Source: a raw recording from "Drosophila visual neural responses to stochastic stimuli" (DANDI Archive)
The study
The authors image neurons of the motion-detection circuit in the optic lobe of living fruit flies by two-photon microscopy during visual stimulation. They alter ion channel expression in single cell types to ask how the timing of inputs to direction-selective cells sets the speed tuning of motion detection.

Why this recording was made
It is one of many, from control flies and flies with manipulated potassium channels, and was not chosen for what it shows. This female carries RNAi against the potassium channel slowpoke in Mi1, a medulla neuron that excites T4 cells. Mi1 expresses GCaMP6f, which brightens as calcium rises (excitation 930 nm). One fluorescence panel; 59.69 s, 195 frames, each averaging 4 raw frames (1449-2228 of 11577), so fast changes are blurred. Times assume 13 Hz; the series header says 3 Hz, taken to be an error. The stimulus during the clip is not stored; horizontal stripes or uniform flicker are probably stray light. Stored frames appear already motion-corrected, with black margins and possible jumps; 180 strongly shifted raw frames were moved back. Smoothing 1 px, fixed contrast, enlarged 2x, no bleaching correction. Scale and orientation unknown.

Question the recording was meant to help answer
How does Mi1 calcium behave over time during visual stimulation when slowpoke is targeted by RNAi?

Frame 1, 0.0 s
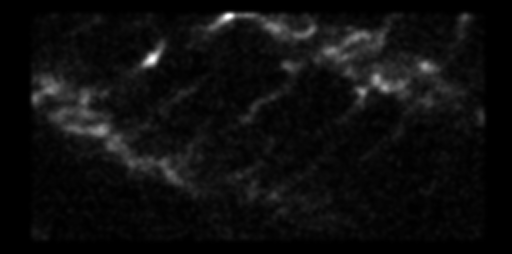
Mi1 neurons repeat once per visual column and span the medulla, with dendrites in layers M1 and M5 and terminals in M9-10. From other work, photoreceptors drive L1, a glutamatergic cell that inhibits its targets. Brightening hyperpolarizes L1 and relieves that inhibition, so Mi1 depolarizes in a graded way and calcium enters. Glutamate-gated chloride channels are needed for this response, but removing them from Mi1 alone does not abolish it, so other synapses also shape it [PMC6845231]. Mi1 terminals release acetylcholine onto T4 dendrites in M10 [PMC5435463]. Because T4 compares inputs arriving at different times, the rise and decay of Mi1 activity should matter for speed tuning. Slowpoke, a potassium channel opened by depolarization and calcium, normally helps repolarize the membrane; its loss could prolong or enlarge Mi1 responses, or be compensated.

In this plane, the Mi1 population probably shows two arbor layers: patchy GCaMP6f bands on either side of a dark neuropil, crossed obliquely by thin neurites that are likely axon shafts. Short processes also continue beyond the upper band at the same slant, so the two bands may be M1 and M5, with the terminals onto T4 out of view, as in a control recording of the same dataset. Several swellings and one isolated process are much brighter than their neighbours, which could mean higher calcium, more indicator or better focus. One frame gives no baseline, so neither the response state nor any effect of the RNAi can be judged yet.

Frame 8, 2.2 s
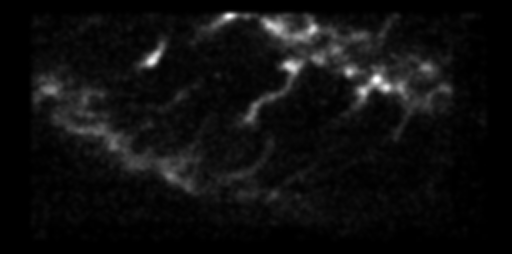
Several Mi1 columns in the upper band may be gaining calcium, but much of the change probably comes from the brain shifting through the focal plane. The winding neurite and the swelling where it meets the upper band dim slightly by 0.3 s, are clearly brighter by 1.2 s, hold, then reach their brightest at 2.2 s, the swelling at more than twice its starting signal. The loop-shaped arbor gains about three quarters and the cluster of swellings about 40%, though the cluster dips at 1.2 s while the winding column is rising. Sustained depolarization that keeps calcium channels open could do this. Yet a curved process above the lower band also becomes clearer, and a neighbouring patch of the upper band fades and changes shape, as expected if tissue moves in depth.

The lower band shows no matching rise, so the two layers are not responding in unison. The isolated bright process stays almost steady, which makes strong labelling or stable high calcium likelier than a brief response. A two-second build-up is slow beside Mi1's usual flash responses in other work, but without stimulus timing it cannot be credited to slowpoke loss.

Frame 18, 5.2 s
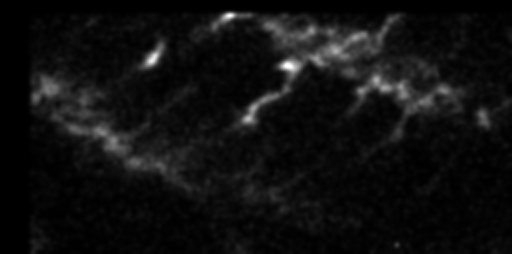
The Mi1 column with the winding neurite climbs to a sustained high, probably through some mixture of calcium entry and tissue sliding into focus. Its swelling and neurite dim by 2.5-3.4 s, rise again by 4.0 s and then stay bright to 5.2 s, at about three times the swelling's starting level. The earlier brightening was therefore the first step of an uneven build-up, and maintained depolarization in this column is possible.

The surrounding Mi1 arbors show that the plane is also moving. The loop-shaped arbor fades between 3.1 and 4.3 s while an oblique process beside it emerges by 4.6 s. The adjacent arbor strengthens and its shaft can be followed farther into the dark neuropil by 4.3 s, and the curved process above the lower band fades. New outlines and losses beside gains fit brain movement in depth. The patch beyond the band's end appears as the recorded field shifts to include it.

The bright cluster of swellings keeps its shape but dims after 3.1 s, as if calcium were being cleared, although defocus could do the same. The columns are changing in different directions, and nothing here isolates an effect of slowpoke RNAi.

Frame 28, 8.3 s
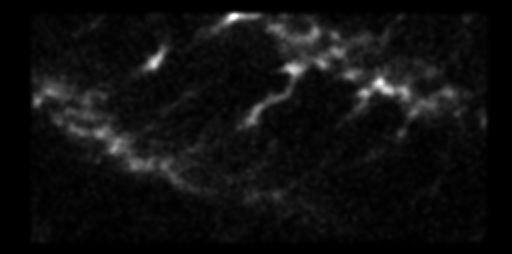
One Mi1 column now gives the clearest candidate for a calcium transient so far. Its cluster of swellings and the short neurite below keep their outline but brighten sharply between 6.8 and 7.4 s, stay bright at 7.7 s and are fading by 8.3 s. Depolarization opening calcium channels, followed by extrusion and buffering, could produce this. The adjacent arbor does not rise with it, which fits each Mi1 sampling its own small patch of visual space: a spatially varying stimulus would drive columns separately. The winding neurite's column simply stays high.

Focus still competes. At 5.8 s the cluster and the adjacent arbor brighten together, the adjacent shaft reaching its clearest yet, then that shaft fades as the cluster peaks, and the upper band is redrawn by 8.3 s, so tissue is still moving in depth. The decay takes roughly a second, but indicator kinetics and averaging stretch it, so slow repolarization from slowpoke loss cannot be inferred.

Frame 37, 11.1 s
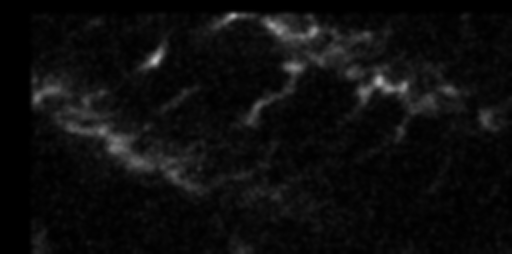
The Mi1 column with the winding neurite loses about half its signal, while the cluster's column flickers on a falling trend. The winding swelling and neurite hold until 8.9 s and then dim steadily to 11.1 s without rebounding. That could be calcium slowly clearing from one cell after its earlier sustained high, or drift out of focus.

The cluster of swellings brightens again several times rather than once: it is highest at 8.9 s, dips, returns at 9.5 s, dims by 9.8 s, recovers at 10.2-10.5 s and is clearly dimmer by 11.1 s, each peak no higher than the last. Repeated small depolarizations as the stimulus changes in that column's patch of visual space could do this, as could a shaking brain. The shaft of the adjacent arbor is faint at 10.5 s and partly returns at 11.1 s, the same opposition seen during the first rise, and the isolated process also dips and partly recovers, so tissue rocking through the focal plane remains possible. If the cluster's last fall is calcium, much of it takes only about 0.6 s, so it gives no sign of markedly prolonged activity from slowpoke loss.

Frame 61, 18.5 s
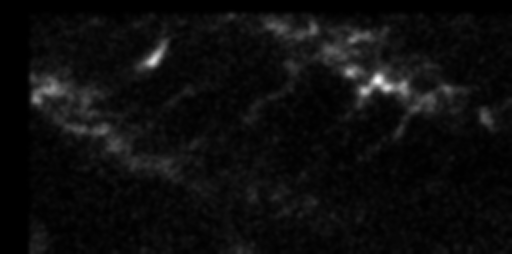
The Mi1 processes change on different schedules, which probably reflects separate input to different columns, with focus also shifting. The winding neurite and its swelling keep dimming until about 14.5 s, by then having lost most of their signal, and stay faint. Calcium clearing to rest or defocus could explain this; bleaching alone is unlikely while others recover.

The isolated process dims until 14.8 s, then brightens strongly by 17.2 s and stays high, keeping much the same outline. A slow fall and return of calcium could do this, so my early reading of stable high calcium no longer holds. The nearby end of the lower band falls and recovers in step with it, and lies along the line of the process, so the two are probably shaft and arbor of one column sharing a calcium signal. The middle of that band instead fades after 13.8 s, so either that column is independent or the tissue tilts.

The cluster dims at 13.5 s, is bright again at 14.8 s and jumps once more at 18.2 s. This time the adjacent shaft brightens with it, so their earlier opposition was not consistent and simple rocking explains the peaks less well. Without stimulus timing, these changes cannot be tied to slowpoke.

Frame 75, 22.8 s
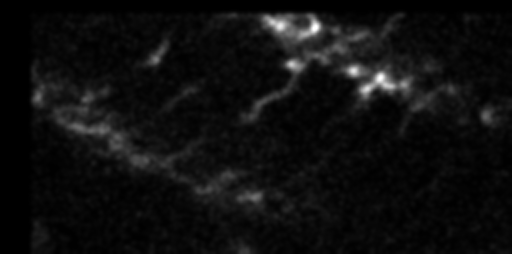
Several Mi1 columns brighten, but the plane probably also returns toward a depth sampled near the start. The loop-shaped arbor, which faded after 3.1 s, reappears by 20.6 s and grows brighter through 22.2 s. The winding neurite and its swelling then rise sharply between 22.2 and 22.8 s, together with the cluster, which had dimmed by 20.0 s. Calcium entry shared across these columns could explain so fast a rise. Yet thin branches in the upper band sharpen and a farther stretch of the lower band emerges, as new focus would produce.

The adjacent shaft is mostly clearer while the cluster is dim and fainter at 19.1 s, when it is bright, so the rocking explanation I weakened at 18.5 s regains support. Focus may not explain everything: the isolated process, steady early on, dims after 21.2 s, through falling calcium or tilt. The winding neurite's recovery argues against bleaching there. None of this isolates a decay that could test slowpoke's role.

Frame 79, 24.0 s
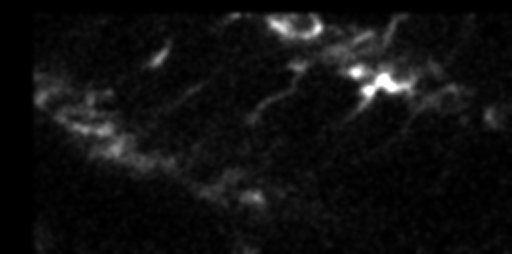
The Mi1 column with the cluster of swellings makes its strongest rise so far, probably combining calcium entry with a better-focused arbor. Its swellings change little until 23.4 s, then brighten through 23.7 s to merge at the display ceiling by 24.0 s, which hides the true peak. The neurite below brightens too and can be followed farther into the neuropil. Depolarization spreading through a single cell could raise calcium in all these parts, but a neurite tilting into the plane would also lengthen this way. The adjacent shaft is also clear at 23.7 s, so simple opposition through rocking again fails.

The winding neurite's swelling instead falls by about 40% within one frame by 23.1 s and stays dim, while its neurite fades somewhat less. Calcium in Mi1 arbors can fall nearly this fast in other recordings, so clearance after a brief depolarization is possible, although the redrawn branches of the upper band show that focus changes too. The two columns move in opposite directions, so the shared calcium entry I proposed at 22.8 s did not last. The cluster has not yet decayed, so slowpoke's role in repolarization remains untested.

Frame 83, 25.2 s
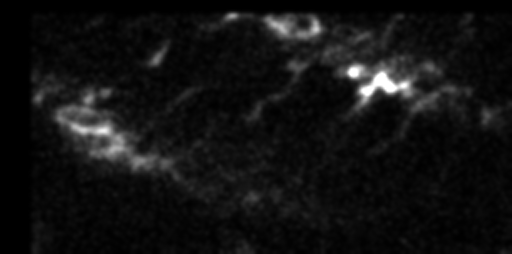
The Mi1 arbors toward one end of the lower band brighten and sharpen, probably through a combination of refocusing and possible calcium entry. Between 24.0 and 25.2 s, diffuse patches resolve into two ring-like arbors, which gain more than half their signal, and the strand between them brightens. Calcium could raise the signal, but crisper outlines and dark centres favour focus. Meanwhile, a patch farther along the band fades, mostly by 24.6 s, as tilting tissue would produce. The isolated process and the very end of the band dim slightly together, as they also did around 14 s, so they still behave as parts of one column while the ring-like arbors beside them do the opposite.

The cluster dips slightly at 24.3 s and then pushes further against the display ceiling by 25.2 s, with its unclipped neurite brightening as well. Calcium is therefore probably being held up or still rising in this column, which slowpoke loss might favour, but continuing visual drive or improving focus would look the same. The adjacent shaft can be traced faintly toward the lower band at 24.3 and 24.6 s, supporting the idea that these neurites link the two arbor layers.

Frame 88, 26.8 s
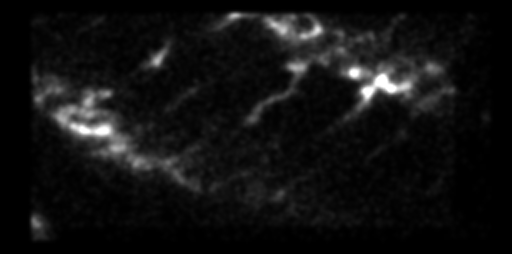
One Mi1 arbor in the lower band now gives a reasonable candidate for a calcium rise, although the brain is still moving. The ring-like arbor keeps its outline as it brightens progressively from 25.8 to 26.8 s, while its neighbour peaks around 25.8 to 26.2 s and then dims. Columns depolarizing at different times could do this, but the isolated process recovers over the same late interval, so tilt could serve too.

The winding neurite and its swelling strengthen until about 26.5 s. From 25.8 s a faint process rises from the lower band almost in line with the neurite's tip, so this is probably one columnar shaft joining both arbor layers. Its appearance, with the adjacent shaft's fading, favours refocusing; the advancing blank margins confirm lateral brain shifts.

The cluster's saturated area shrinks modestly by 26.8 s, perhaps as calcium begins to clear. After nearly three seconds near the ceiling, prolonged activity remains possible, but slowpoke's contribution cannot be separated from clipping, focus or continuing stimulation.

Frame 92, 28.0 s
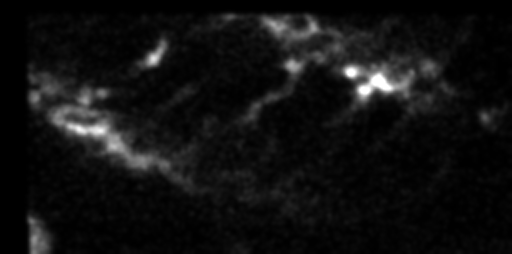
A probable Mi1 cell body comes into view as the brain shifts again. At 28.0 s a rounded, bright body stands beyond the lower band at the field edge, where only a faint corner showed before, partly because the recorded field jumps and mostly because the plane has moved in depth. Medulla cell bodies lie outside the neuropil next to M1, so the lower band is probably the M1 side, and the upper band is then more likely M5 than the terminals onto T4.

The Mi1 arbor with the ring outline may be starting to clear calcium. Its brightest strand holds until about 27.4 s and is modestly dimmer by 28.0 s, with the ring still recognizable. At the same moment the neighbouring strand brightens, the loop-shaped arbor fades and the patch beyond the upper band's end returns, so a new depth explains the change at least as well.

The cluster's swellings stay near the display ceiling, now for about four seconds. Its unclipped neurite holds nearly level until 27.7 s and dims only at the shift. That is compatible with sustained depolarization in this column, yet gives no repolarization rate for judging slowpoke loss.

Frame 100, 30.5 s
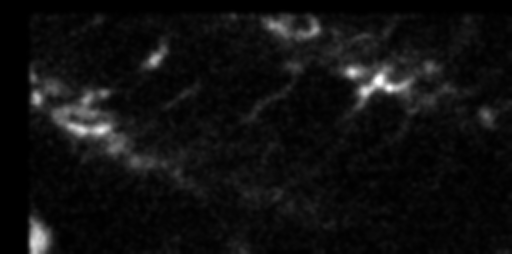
The Mi1 column with the cluster of swellings finally comes partly off the display ceiling, probably as calcium begins to clear, although focus may contribute. Its swellings peak at 28.3 s, shrink by 28.9 s and partly recover by 29.5 s. They then dim and separate by 30.5 s, while their branched outline stays crisp, which is not what simple blurring would produce. Calcium extrusion after weaker depolarization fits. However, the winding neurite, its swelling and the adjacent shaft also fade after 29.5 s, so either several columns lose drive together or the plane shifts.

The ring-like arbor recovers to near its earlier peak at 28.9 s and then declines slowly, about 15% by 30.5 s, while the strand beside it drops within 0.6 s after 28.3 s. Slow calcium clearance or gradual defocus could produce the ring's decline. The probable cell body beyond the lower band is fully in view from 28.9 s, so the plane is still at a depth that reaches the cortex. At 29.5 s the cluster's neurite can be traced faintly toward the lower band, supporting a columnar link. The cluster's renewed rise and hidden peak prevent a clean decay measurement, so prolonged activity from slowpoke loss remains unproven.

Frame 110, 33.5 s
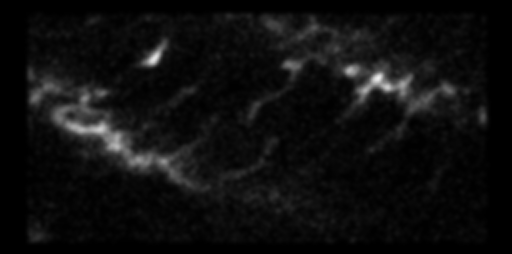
The Mi1 column with the cluster of swellings makes another rise and fall, probably a calcium transient on top of a slower decline. Its swellings jump by about a quarter between 31.4 and 31.7 s, then dim steadily to 33.5 s, leaving little of them near the display ceiling. The rise is abrupt and the fall through 32.9 s keeps the branched outline crisp, as calcium entry and extrusion would. The winding neurite rises only slightly, peaking a frame later at 32.0 s, so shared movement explains little of the jump. The ring-like arbor goes on fading slowly, without a matching peak.

By 33.5 s the plane has clearly changed depth: the probable cell body beyond the lower band is gone, the adjacent arbor and shaft emerge, the curved process above the lower band returns, and the cluster gains a forked branch, while the loop-shaped arbor loses its outline. The fall over almost two seconds therefore mixes calcium and focus, and without stimulus timing cannot show whether slowpoke loss slows repolarization.

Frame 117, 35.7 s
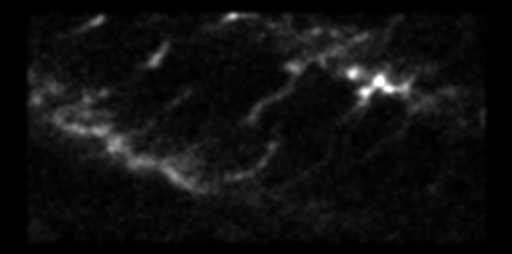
Two Mi1 columns now rise one after the other, which suits separate depolarizations better than a shared shift. The winding neurite's swelling climbs from 33.5 s to a peak at 34.5 s, with its neurite brightening too, and loses much of that gain by 35.1 s. During this the cluster of swellings sits at a low near 34.2 s. The cluster then changes modestly until 35.1 s and climbs to the display ceiling by 35.7 s, its swellings brightening together in nearly the same branched outline while the winding swelling shows no sustained rise.

The short neurite below the cluster brightens with it, by about 60% above background, at least as much in proportion as the partly clipped swellings. Depolarization spreading through the whole cell would do this.

Focus still contributes. An oblique process emerges in the upper band by 35.4 s, the curved process above the lower band strengthens, and a faint shaft nearly links the cluster's neurite to that band, supporting a columnar link. The ring-like arbor and isolated process fade gradually, through calcium clearance or tilt. With the cluster still rising, there is no new decay with which to test slowpoke's role.

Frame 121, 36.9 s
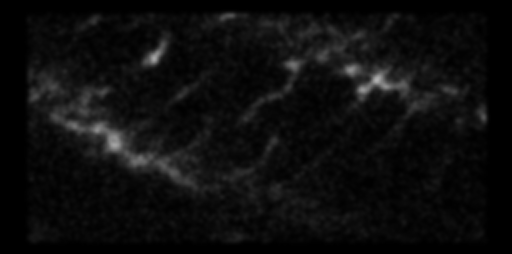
The Mi1 column with the cluster of swellings probably clears calcium after a brief rise. Its swellings leave the display ceiling and lose most of their signal between 35.7 and 36.3 s, then change little to 36.9 s. Their branched outline stays recognizable, and the winding neurite's swelling brightens at 36.0 s while the cluster is already falling. Weaker depolarization followed by calcium extrusion in one column would fit both better than a uniform focus loss. From the start of the climb near 35.1 s, rise and main fall together take little over a second, so the plateau of several seconds after 24.0 s is not an obligatory feature of this column's activity.

Movement still contributes: the curved process and upper band fade, the adjacent shaft and a thin shaft near the isolated process become clearer by 36.9 s, and the isolated process brightens until 36.6 s. Clipping hides the peak, so the decay rate is uncertain, but it gives no sign of markedly slow repolarization from slowpoke RNAi.

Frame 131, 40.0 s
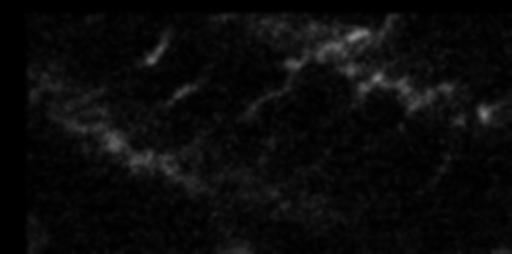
The Mi1 arbors in the lower band lose signal, probably through both tilt out of the focal plane and lower calcium. The ring-like arbor halves, continuing a slow decline, and the whole band is faint and diffuse by 40.0 s, its strand blurring as it fades. The isolated process stays bright until 39.1 s before dropping, and the band's end, which tracks it, drops then too. A shared loss of visual drive could lower calcium across columns, but the upper band gains an oblique branch by 39.1 s and a bright patch by 40.0 s, so the Mi1 population is not simply falling silent. The winding neurite's swelling flares at 39.4 s and fades by 40.0 s, a possible brief calcium rise, though its neurite sharpens with it.

The cluster changes little until 38.2 s, then loses a third of its signal within about 0.6 s and drifts lower without rebounding. The fast fall at 36 s was therefore followed by a low shelf lasting nearly two seconds before this second step. Lingering depolarization after slowpoke loss could hold such a shelf, but so could continued input or a fixed resting signal followed by defocus.

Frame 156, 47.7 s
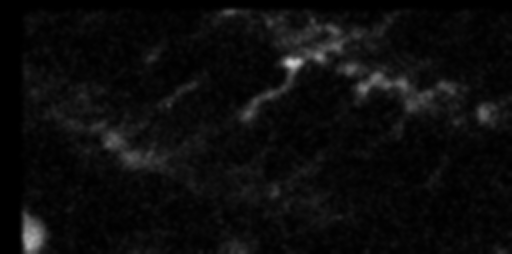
One Mi1 column probably raises its calcium after almost every process in view has gone faint. By 42.5-44.0 s the ring-like arbor, band end, isolated process, cluster and winding neurite all sit at or near their lowest, as shared loss of drive, defocus or some bleaching would produce. The winding neurite and its swelling begin to recover by 44.6 s and peak at 46.8-47.1 s at about four times their low, with only a modest decline by 47.7 s. Depolarization spreading through one cell could brighten both parts. The cluster makes a smaller, sudden rise at 47.1 s, and the isolated process does not respond.

Refocusing certainly contributes. At 46.5 s the upper band beside the swelling is redrawn, and a thin process runs from the lower band almost to the neurite's tip, strengthening the case for one columnar shaft. The probable cell body beyond the lower band emerges from 45.5 s and is bright by 46.2 s, in the same place as at 28.0-32.3 s, so the plane has returned toward that depth. Its return supports the lower band facing the cortex and lying in M1, with the terminals onto T4 probably out of view.

The isolated process dims by 41.2 s and stays faint. The sustained brightness has not yet decayed, so slowpoke's role in repolarization remains untested.

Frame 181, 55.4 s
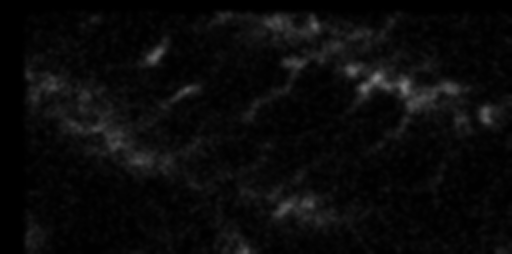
The Mi1 column with the cluster of swellings has a sharp transient, probably calcium entry in one cell. Its signal rises by two thirds between 47.7 and 48.0 s, remains high at 48.3 s and is mostly gone by 48.6-48.9 s, with the outline unchanged. The isolated process and lower band do not follow. A smaller rise comes at 51.1 s, and the adjacent arbor and its shaft brighten on their own at 54.8-55.1 s. Local visual drive would produce such separate timings.

The column with the winding neurite probably clears calcium over several seconds, though movement in depth may account for much of the loss. Its swelling peaks at 48.3 s, weakens by 48.9 s, further by 50.2 s, and is dim by 51.7 s, with its path still traceable. This fall is slower than the cluster's, but continued input or gradual defocus could prolong it, so it is not evidence of slowed repolarization from slowpoke loss.

The plane is certainly moving: the probable cell body nearly vanishes by 49.2 s. Later, the isolated process and nearby end of the lower band recover together and arbors farther along that band emerge, while its middle fades after 50.2 s. These gains argue against bleaching alone.

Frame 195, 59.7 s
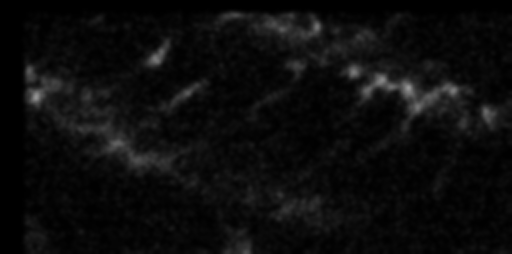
The Mi1 column with the cluster of swellings probably has a last brief calcium transient. Its swellings brighten together by 56.0 s, return near their starting level by 56.9 s and are dimmer by 57.5 s, while the adjacent arbor does not rise. Depolarization in one column followed by calcium extrusion fits, although a nearby upper-band process also flares at 56.0 s and the adjacent shaft sharpens, so focus contributes. That shaft can be followed almost to the lower band at 56.0 and 59.1 s, good support for a columnar axon.

The isolated process and the lower band's nearby end rise together and both peak at 56.6 s, more than doubling, as shaft and arbor of one column would. The process then fades while the band end stays high to about 58.8 s; calcium may clear more slowly in the arbor, or tilt may favour it. The adjacent arbor strengthens at 59.1-59.7 s as its branches sharpen, favouring refocusing.

Across the minute, brief events show that Mi1 signals can fall within about a second despite slowpoke RNAi. Without stimulus timing, matched controls or stable focus, subtler slowing, or no effect, remains possible.

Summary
Mi1 neurons carry brightness signals through the medulla, one per visual column, and excite T4. Light relieves L1's inhibition, Mi1 depolarizes, and calcium entry brightens GCaMP6f. Potassium channels, normally including slowpoke, help repolarize it.

The Mi1 population showed two arbor bands joined by columnar shafts. A probable cell body lay beyond the lower band and shafts continued past the upper one, so the bands are probably M1 and M5. The columns never gave a clear unified response. The cluster of swellings gave the best calcium candidates: rises near 7.4 and 18.2 s, a high near the display ceiling from 24.0 to about 30 s, and further peaks at 31.7, 35.7, 48.0 and 56.0 s. The winding neurite's column was high from 4.0 to about 9 s, nearly dark by 14.5 s, and rose again near 26.5, 34.5, 36.0, 39.4 and 46.5-48.3 s. The isolated process and the near end of the lower band rose and fell together, last at 56.6 s. The ring-like arbor climbed to 26.8 s and then faded slowly to about 40 s. The brain repeatedly moved in depth, and almost everything was faint at 42-44 s; processes that recovered later argue against bleaching as the sole cause.

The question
This movie answers the question partly for calcium over time, and not at all for slowpoke's effect. Changes lasting a few seconds or less were shared within a column, between arbor and neurite or neighbouring swellings (correlations about 0.7-0.9), but hardly between columns (0.24 or less, as expected by chance). That fits column-by-column calcium signals better than one rigid rocking of the tissue. The slower rise and fall from 22 to 40 s was shared by the cluster and the ring-like arbor, which have no fast changes in common, so it may be largely focus or a tissue-wide change.

Brief events mostly fell within about a second, as after 35.7 and 48.0 s. Half-falls near 0.6 s were typical here, in one control fly and in one other RNAi fly, while a second RNAi fly looked slower. Focus, stimulus and selection were not matched and frames are 0.31 s apart, so this is not a test. The cluster's long high, its shelf to 38.2 s and the winding column's slow fall leave prolonged activity possible, but clipping, focus and continuing input could explain them. Without stimulus times, enough controls or a measure of knockdown, slowing, compensation or no effect all remain open.

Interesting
1. The cluster's column rises repeatedly and at irregular intervals while its neighbours mostly do not; the winding column peaks at 34.5 s when the cluster is low. This could be local visual drive or spontaneous activity. Confidence is moderate that the timings are column-specific and low on the cause; volumetric imaging with a calcium-insensitive marker, in darkness and with timed flashes, would separate them.

2. The isolated process and the near end of the lower band change together all through the minute, but after 56.6 s the band end stays high for about two seconds while the process fades. They are probably shaft and arbor of one Mi1, perhaps clearing calcium at different rates, or tilt may favour the arbor. Confidence is moderate for one column and low for different clearance; ratiometric imaging of single labelled Mi1 cells would show whether the compartments differ.

3. A rounded body appears beyond the lower band at 28.0-32.3 s and again at 45.5-48.6 s. In a control fly, cell bodies lie in this position and shafts run on past the second band. The bands are therefore probably M1 and M5, where Mi1 has its dendrites [PMC7655108], and the terminals that drive T4 may not be in view. Confidence is moderate; a depth stack with a layer marker and T4 labelling would settle it.

